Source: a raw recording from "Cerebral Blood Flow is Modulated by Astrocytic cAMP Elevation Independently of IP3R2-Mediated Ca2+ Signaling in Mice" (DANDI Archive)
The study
Astrocytes wrap the brain's blood vessels. The authors ask whether a rise in astrocytic cAMP changes vessel diameter, and whether that needs calcium release through the IP3 receptor type 2 (IP3R2). bPAC, a bacterial enzyme that makes cAMP under blue light, is expressed in mouse cortical astrocytes by AAV.

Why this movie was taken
It is one of many recordings comparing IP3R2 knockout with wild-type and control mice; it was not chosen for what it shows and may be uneventful. Awake female IP3R2 knockout with bPAC, 16 weeks, session label ROI3; somatosensory cortex from above, one-photon macroscope. Albumin-mScarlet labels blood plasma, so surface vessels are bright. Left: fluorescence. Right: smoothed change from the first 14 s, black -5% to white +5%, mid-grey none. Lines of one sign along both walls suggest a width change; opposite signs suggest movement. Blue light 14.2 to 15.2 s; dimming of all vessels during it is camera leak. Clip 0 to 89.4 s, 0.6 s per frame (3 raw frames averaged), an excerpt of a longer recording. Sideways shifts and broad brightness changes were corrected; slow, even brightening can come from the background bleaching. Scale not recorded.

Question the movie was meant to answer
Does the width of surface vessels change after the light pulse in a mouse lacking IP3R2, and if so which vessels, in which direction and when?

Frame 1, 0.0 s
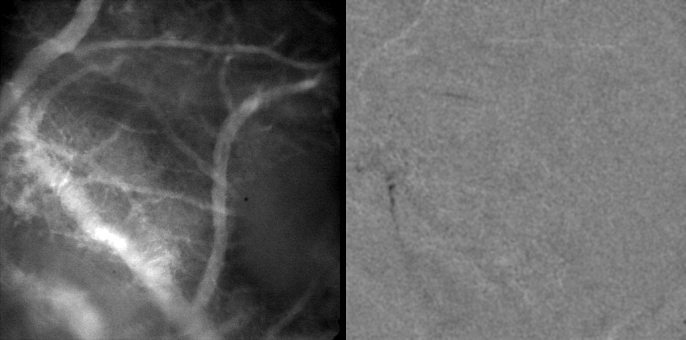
This is the surface blood supply of the somatosensory cortex in an awake mouse, with albumin-mScarlet filling the plasma so that each lumen shows up. Pial arterioles, ringed by contractile smooth muscle, set flow into the cortex, while thin-walled venules collect it and mostly follow pressure passively. The thick curved vessel joined by several thin side branches is probably a vein, and the slender, even vessel crossing the far side of the field may be an arteriole, but flow direction is not visible. Astrocyte endfeet cover vessels within the tissue and underlie the pial surface. Here astrocytes carry bPAC, so blue light should raise their cAMP; without IP3R2, most calcium release from their internal stores should be missing. Any later width change would therefore suggest a route that does not need this release.

The pulse is still 14 s away, and the network is near its resting calibre: the change map is almost uniformly grey. The exceptions are a thin dark streak beside the brightest vessel, a fainter one along a small branch, and weak pale lines on the large trunk. These are unpaired, so they more likely reflect slight movement or spontaneous tone and flow fluctuations than clear constriction or dilation.

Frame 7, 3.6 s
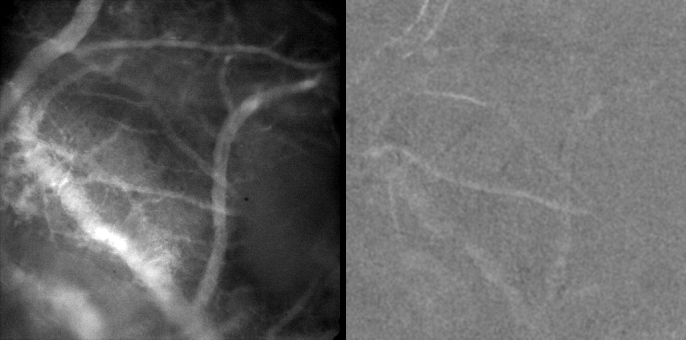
Before any blue light, the vessels already show two kinds of spontaneous change. In the thin branches feeding the curved probable vein, whole lumens brighten or dim within a second or so. One diagonal branch brightens at 1.2 s, darkens at 1.8 to 2.4 s and then recovers, while the branch crossing from the brightest vessel is dark at 1.8 s and pale by 3.6 s. Such single stripes filling a narrow lumen probably reflect passing changes in red-cell content, since red cells displace labelled plasma and absorb light, although small width or focus changes could contribute. This probably also explains the dark branch streak I attributed to movement or tone.

The trunk at the far corner behaves differently: it dilates on its own, with pale lines along both walls, by close to 9% at 3.0 s, and has lost about half of that by 3.6 s. Its slender branch widens with it but peaks slightly earlier, at 2.4 s, and a small vessel at the opposite corner pales at 2.4 to 3.0 s too. Vessels so far apart relaxing together suggest a shared drive to arteriolar smooth muscle, perhaps arousal or movement. It cannot be a bPAC response, and a post-pulse effect must exceed this baseline.

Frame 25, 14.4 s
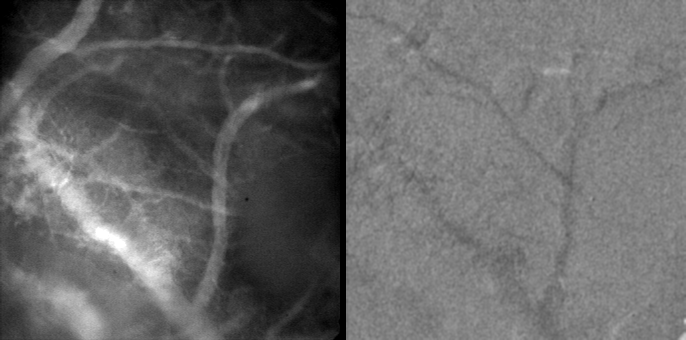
The network keeps fluctuating spontaneously until the blue light arrives, and the astrocytes are only now receiving it. The branch crossing toward the probable vein turns from pale to dark near the brightest vessel at 5.4 s. The darkening reaches further along the branch by 7.2 s, and by 10.8 s the near part is pale while the far part is dark. Fronts that start near the brightest vessel and then travel along one lumen strengthen the red-cell explanation over a uniform width change, and suggest flow toward the curved vessel. A small neighbouring branch changes in step, so the two probably share a blood source or outlet.

The corner trunk loses its paired pale edges by 5.4 s and from then on varies by only about 1.4% around a steady width. Its weak dark edges at 7.2 s and mainly one-sided dark line at 12.6 s are therefore probably its quiet resting calibre, compared with a reference that includes the dilation at 3.0 s, rather than true constriction.

At 14.4 s, bPAC should be starting to make cAMP. The dimming of the vein and brightest vessel coincides with the light leak, so it cannot be read as constriction. The diagonal branch differs: its upper part was already darkening at 13.8 s, before the pulse, so red-cell-rich blood had probably begun to enter it.

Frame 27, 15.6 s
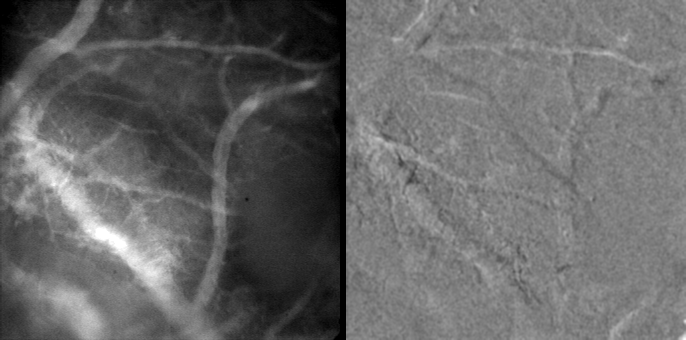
The smallest probable arterioles may be starting to widen as the blue light ends, while the trunk has not. The slender branch is pale along its length and some 3 to 5% wider than in the quiet seconds before the pulse, about twice its usual scatter, and the small vessel at the opposite corner, pale since the light came on, is paler still. The trunk at the far corner has a pale line along one wall and a dark one along the other with no net change in width, which means displacement. Fine adjacent dark and pale lines around the brightest vessel and its twigs, and opposite shifts of the curved vessel's two walls, show that the brain surface moved too. The mouse may have reacted to the flash, though its behaviour is not visible.

bPAC has had only about 1.4 s since light onset; cAMP is probably still building up, so a change this abrupt is weak evidence for an astrocyte-driven response. Sustained paired edges on the trunk would be stronger.

The branch crossing from the brightest vessel is pale near its start, and the diagonal branch darkens down its lower part at 15.0 s as the vein recovers. It stays faintly dark after the light, as expected if red-cell-rich blood is passing through it.

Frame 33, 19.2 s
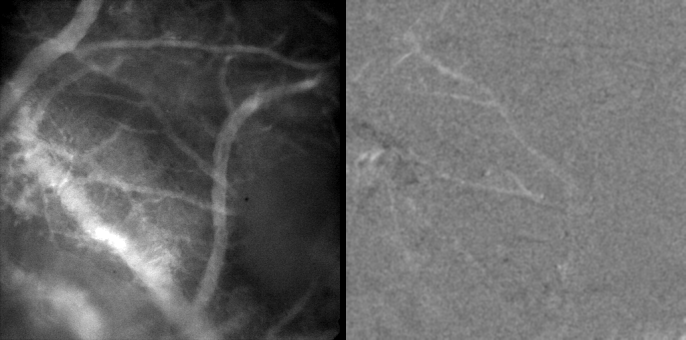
The trunk and its slender branch dilate together just after the light, then return to baseline. The trunk gains pale lines along both walls, is about 6% wider at 16.2 s and 9 to 10% wider at 16.8 s, and is back to its resting width by 19.8 s. The slender branch is about 8% wider at 16.2 to 16.8 s and recovers sooner, by 18.0 s. The small vessel at the opposite corner pales over the same seconds.

Smooth muscle relaxing in connected vessels would fit and supports their arteriolar identity. The downstream branch starting and ending first would suit a dilation conducted back up the tree, as sensory stimulation produces in awake mice (PMC7481125). Such a fast, brief response could be arousal or sensory hyperaemia, or a direct effect of blue light, which relaxes arteriolar smooth muscle and dilates surface arterioles but not veins in mice without any light-driven protein (PMC5290324). It is also no larger than the spontaneous dilation at 3.0 s. Astrocytic cAMP remains possible, but this recording alone cannot separate these.

The probable vein does not widen. A thin branch brightens abruptly at 18.6 s and fades as the diagonal branch brightens throughout at 19.2 s, more like plasma-rich blood passing than dilation.

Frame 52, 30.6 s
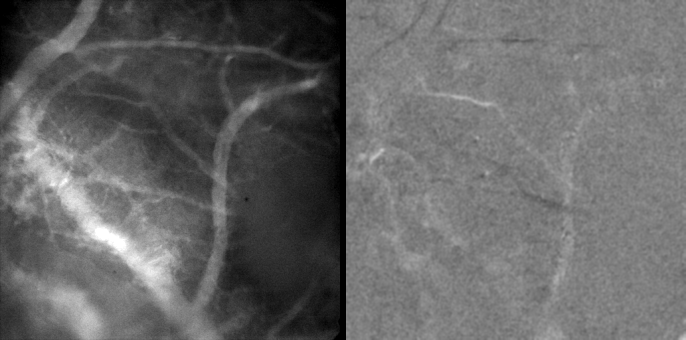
The trunk settles back to its resting calibre, with only small swings on either side. It is about 2.5% wider at 21.0 s, when pale wall lines return while the surface also shifts. A dark line mainly along one wall from 25.2 s and dark edges on both walls at 28.2 to 28.8 s mark a narrowing of about 2.5%, roughly twice the quiet scatter seen before the pulse, and it is gone by 30.0 s. At 30.6 s the near part of the slender branch briefly narrows by about 5%. Smooth muscle is probably showing small spontaneous changes in tone; no constriction has replaced the earlier dilation.

Plasma-rich blood probably enters the diagonal branch from a small tributary, which stays mostly bright from 25.2 s. Each streak appears in the tributary or upper diagonal first and reaches the lower diagonal about half a second later, so blood flows toward the large curved vessel, as in converging venules. The crossing branch is instead dark at 22.8 to 25.8 s, so the two carry different blood at the same moment. The curved vessel gains a pale band along one side from 20.4 s, just as the surface shifts, so it has more probably been displaced than widened.

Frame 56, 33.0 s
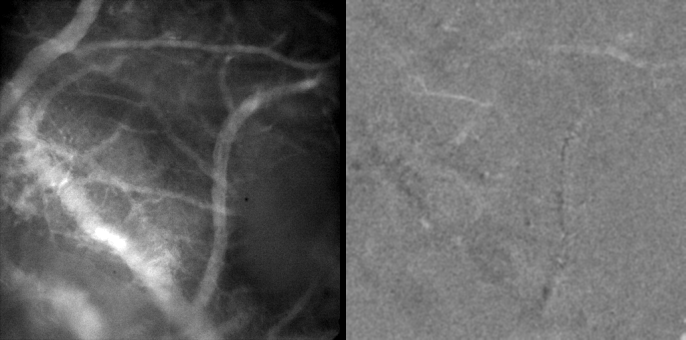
The trunk stays at its resting calibre, so no constriction is building 16 to 18 s after the light. Its width remains within the quiet pre-light range from 31.2 to 33.0 s, and the faint dark wall lines fade. The slender branch recovers from its brief narrowing by 31.8 s, then pales along its far half at 32.4 to 33.0 s. That pale band mostly fills the lumen, so it could be slight dilation or plasma-rich blood. A change that comes and goes within about 2 s argues against a slow, lasting astrocytic cAMP effect, though it does not exclude a small one.

The small tributary empties its plasma-rich blood: the bright stretch shrinks toward the diagonal branch at 31.2 s, fades at 31.8 s and refills by 33.0 s. The tail of the streak leaves the far end first, which again means flow into the diagonal and toward the probable vein.

The probable vein loses its pale lumen, then gains a dark line along one wall with only faint paling opposite, suggesting slight displacement more than narrowing.

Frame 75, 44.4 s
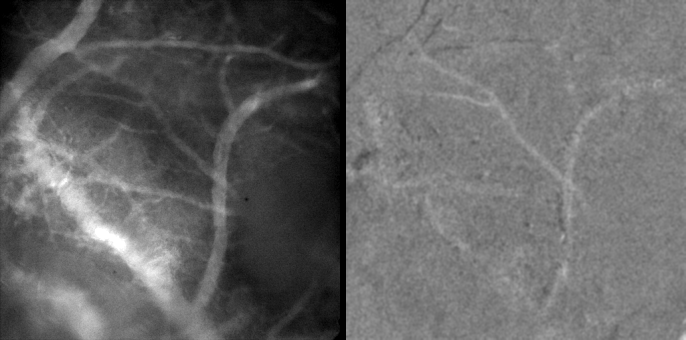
The trunk keeps its resting calibre 18 to 29 s after the light, with brief dips but no persistent constriction. Its walls darken at 36.6, 40.8 and 44.4 s, each time by only about 2 to 2.5% in width, and between these it returns to, or just above, rest, as at 42.0 s. Averaged over the interval it is about 1% narrower than in the quiet seconds before the pulse, within its scatter. Its slender branch also dips, by about 5% at 36.0 s and 3% at 44.4 s, and recovers within a second or two. Smooth-muscle tone is probably fluctuating as it did before the light; a small, slow cAMP effect could be hidden, but none emerges.

Plasma-rich blood fills the tributary at 40.8 s and brightens the diagonal branch by 42.6 s; at 44.4 s the diagonal's upper part is bright as well, while the tributary stays bright. Two sources thus feed one drainage path, sometimes together. The probable vein keeps its pale band along one side without a matching change opposite, suggesting lasting displacement rather than dilation.

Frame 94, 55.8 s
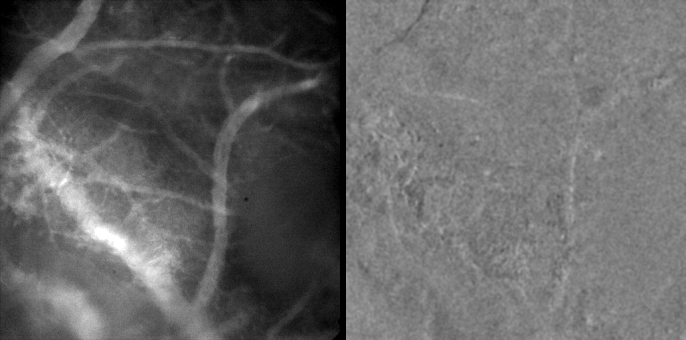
The probable arterioles relax together slightly, without a lasting change in calibre. At 50.4 to 52.8 s the slender branch is up to about 5% wider, and the trunk reaches 2 to 4% wider at 52.8 s, less than half of the dilation just after the light. All are back near rest by 54 to 55.8 s. At 55.8 s a dark line runs along mainly one trunk wall with no change in width, and fine paired texture near the brightest vessel signals tissue movement, so this is displacement rather than constriction. Small shared swings of smooth-muscle tone favour vasomotion over a sustained cAMP effect, though a cAMP contribution cannot be excluded.

Red-cell-rich blood now enters the tributary in a series of waves. Darkening begins at its far end at 45.0 s, reaches the diagonal branch at 45.6 to 46.2 s as the far end clears, and the sequence repeats from 47.4, 50.4, 52.2 and 54.0 s. This order means flow into the diagonal and on toward the curved vessel. The diagonal's streak extends slightly past that vessel, so it may partly cross rather than only join it. The probable vein shows no clear paired widening or narrowing.

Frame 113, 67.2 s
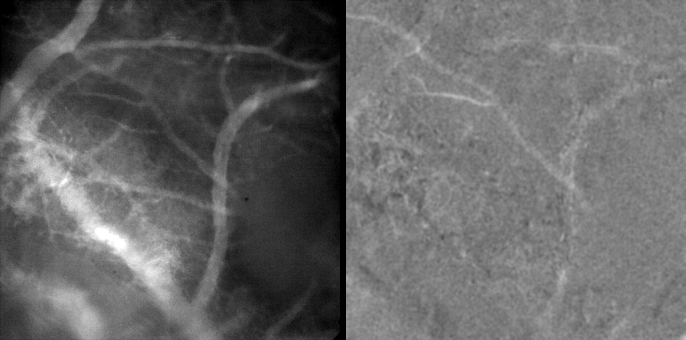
The trunk keeps swinging in tone 42 to 52 s after the light, still without a lasting change in calibre. It narrows by about 3% at 57.6 s, with dark lines on both walls, widens by nearly 3% at 58.8 s together with its slender branch, narrows by 2.5 to 3% again at 65.4 to 66.0 s, and is back near rest by 67.2 s. The two narrowings are about 8 s apart, within the range reported for cortical vasomotion in awake mice (0.05 to 0.25 cycles per second, PMC12361817), so spontaneous smooth-muscle vasomotion is the likeliest cause, although cAMP could still modulate it.

Blood content changes faster in the thin vessels. The crossing branch turns dark repeatedly between 58.8 and 64.2 s, then is pale throughout at 65.4 s; the tributary also turns from dark to bright. At 61.8 s, and again at 67.2 s, a pale streak runs from a fine vessel beyond the trunk, across it, into the diagonal branch. The first had filled the whole diagonal by 62.4 s, so blood flows from the trunk side toward the curved vessel. The diagonal therefore probably passes over or under the trunk and collects blood from several small vessels, consistent with a venule. The probable vein shows no convincing paired width change.

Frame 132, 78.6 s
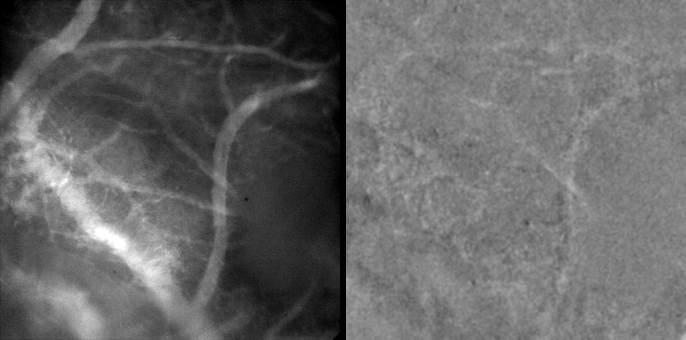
The trunk stays close to its resting calibre about 60 s after the light, so no lasting arteriolar constriction or dilation has emerged. It narrows by about 2% at 67.8 to 68.4 s and again at 70.2 s, is about 2% wider at 74.4 s, and is close to neutral by 78.6 s. Its slender branch dips by about 5% at 70.2 and 75.6 s and recovers within a second or so. These swings are no larger than the fluctuations before the pulse, which suits continuing low-level vasomotion; a small cAMP effect could still be hidden within them.

Blood content remains the liveliest signal. The tributary turns from bright to dark by 68.4 s, and at 73.2 s it is dark again while the diagonal, fed from its upper part, stays bright. Plasma-rich blood then fills the tributary at 75.0 s, brightens the diagonal soon after, and by 78.6 s remains only near their junction. This order again shows flow toward the probable vein. The probable vein itself carries adjacent dark and pale lines, more consistent with slight displacement than a width change.

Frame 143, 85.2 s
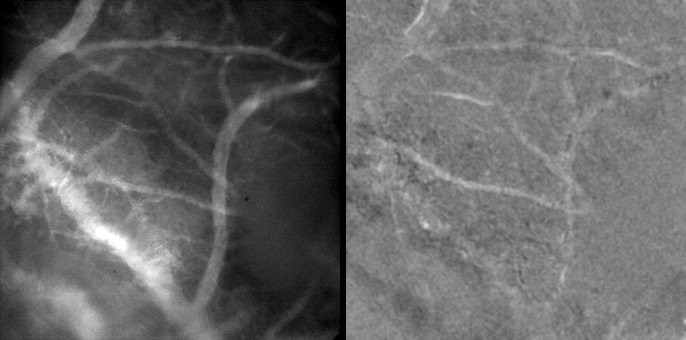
The arterioles begin a second strong dilation, abrupt and shared, about 70 s after the light. After a faint dark line along the trunk's outer wall at 79.8 to 81.6 s, trunk width is near rest at 84.0 s and about 6% greater at 84.6 s, with both walls moving outward. The slender branch is 6 to 9% wider at that moment, and the small vessel at the opposite corner pales and widens in the same frame. By 85.2 s the trunk holds its width while parts of the slender branch are already narrowing back. Such a sudden, widespread relaxation of smooth muscle, like those at 3.0 s and just after the light, fits arousal or movement better than a delayed cAMP effect, although behaviour is not visible.

Plasma-rich blood fills the crossing branch from the brightest vessel: its near part is pale at 84.0 s while the far part is still dark, and the whole branch is pale by 85.2 s. The tributary turns from dark at 82.8 s to bright, together with the lower diagonal. The probable vein keeps unpaired wall lines, with no convincing width change even as the arterioles dilate.

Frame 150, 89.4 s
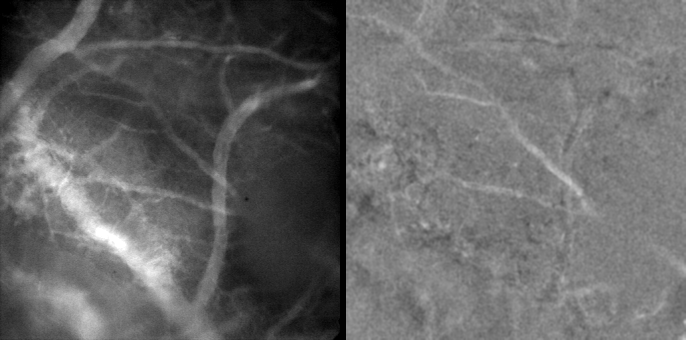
The trunk's dilation peaks about 73 s after the light and then fades. Pale lines edge both walls from 86.4 to 88.2 s, its width is 9 to 10% above rest at 87.0 s, and it is still about 3% wider at 89.4 s. Most of its slender branch has already recovered by 87.6 s and its near part is slightly narrow by 89.4 s. The branch also recovered before the trunk at 3.6 s and 18.0 s, so this is a regular lead of the small vessel rather than independent control. The size matches the dilation after the pulse, and suits arousal or spontaneous tone change; across this clip, no vessel shows a sustained width change attributable to astrocytic cAMP.

Plasma-rich blood sweeps down the diagonal, filling it from beyond the trunk at 87.6 s, brightening its lower part by 88.8 s and clearing first upstream by 89.4 s. The crossing branch likewise fills most strongly near the brightest vessel before clearing there. Both streaks converge just beyond the curved vessel, which does not brighten clearly, so whether they empty into it or into a deeper outlet beside it is unsettled. That vessel also failed to widen while the arterioles did, which still favours a vein.

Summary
Pial arterioles set cortical blood flow through smooth-muscle tone, venules drain it, and astrocytes can influence that tone from their endfeet. Here the trunk and its slender branch, probably arterioles, dilated briefly three times. The trunk widened by about 9% at 3.0 s, before any light; by 9 to 10% at 16.8 s, just after the pulse (14.2 to 15.2 s); and again by 9 to 10% at 87.0 s, after an abrupt start at 84.6 s. A small vessel at the opposite corner took part each time. Between these events the trunk stayed within a few percent of its quiet width, with brief narrowings (clearest at 28.2, 57.6 and 66.0 s) and a slight shared widening near 52.8 s. This suits arousal-like dilations on top of vasomotion.

Thin branches changed mainly in lumen brightness, probably as red-cell content varied. Streaks ran along the diagonal, its tributary and the crossing branch toward the curved vessel. That vessel did not widen in step with the arterioles and shifted mainly along one wall from 20.4 s, so it is probably a displaced vein.

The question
The movie answers partly. After the pulse, the trunk and its slender branch widened for two to four seconds (from about 16.2 s, with the smallest vessels perhaps starting at 15.6 s), and the trunk was back at rest by 19.8 s. No vessel later held a clear new calibre: mean trunk width from 20 to 80 s stayed within about 1% of its quiet pre-light value. The post-pulse dilation was no larger than the spontaneous ones at 3.0 and 87.0 s. Arterioles also widened at 15.6 to 18 s in companion recordings from this mouse and another knockout, but not in the vessels measured in one wild-type, so its timing is probably not chance. Blue light alone dilates surface arterioles without neuronal or astrocyte calcium signals (PMC5290324), and the flash may startle, so it cannot be assigned to astrocytic cAMP. One trial, without cAMP, calcium or behaviour readouts or an opsin-free control, cannot show whether IP3R2 is needed; a small effect could be hidden.

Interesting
Plasma-rich and red-cell-rich blood pass through the thin branches in waves, as in the tributary from 45.0 to 54.0 s. Upstream capillary flow may be redistributing. I am confident of changing lumen content and of its direction, less of its cause. Faster imaging with labelled red cells would test it.

The diagonal and crossing streaks meet just past the curved vessel (88.8 to 89.4 s) without brightening it, so they may dive beside it rather than drain into it. I am unsure. Depth-resolved two-photon imaging and a smooth-muscle label would settle it.

The slender branch tended to lead: it peaked at 2.4 s against 3.0 s in the trunk, and recovered earlier after all three dilations. This hints at relaxation conducted from small arterioles back to the trunk, as in sensory hyperaemia (PMC7481125), and persisting without IP3R2. Confidence is moderate at this frame rate. Long unstimulated recordings of both genotypes, with diameter, pupil and movement tracking, would test it.

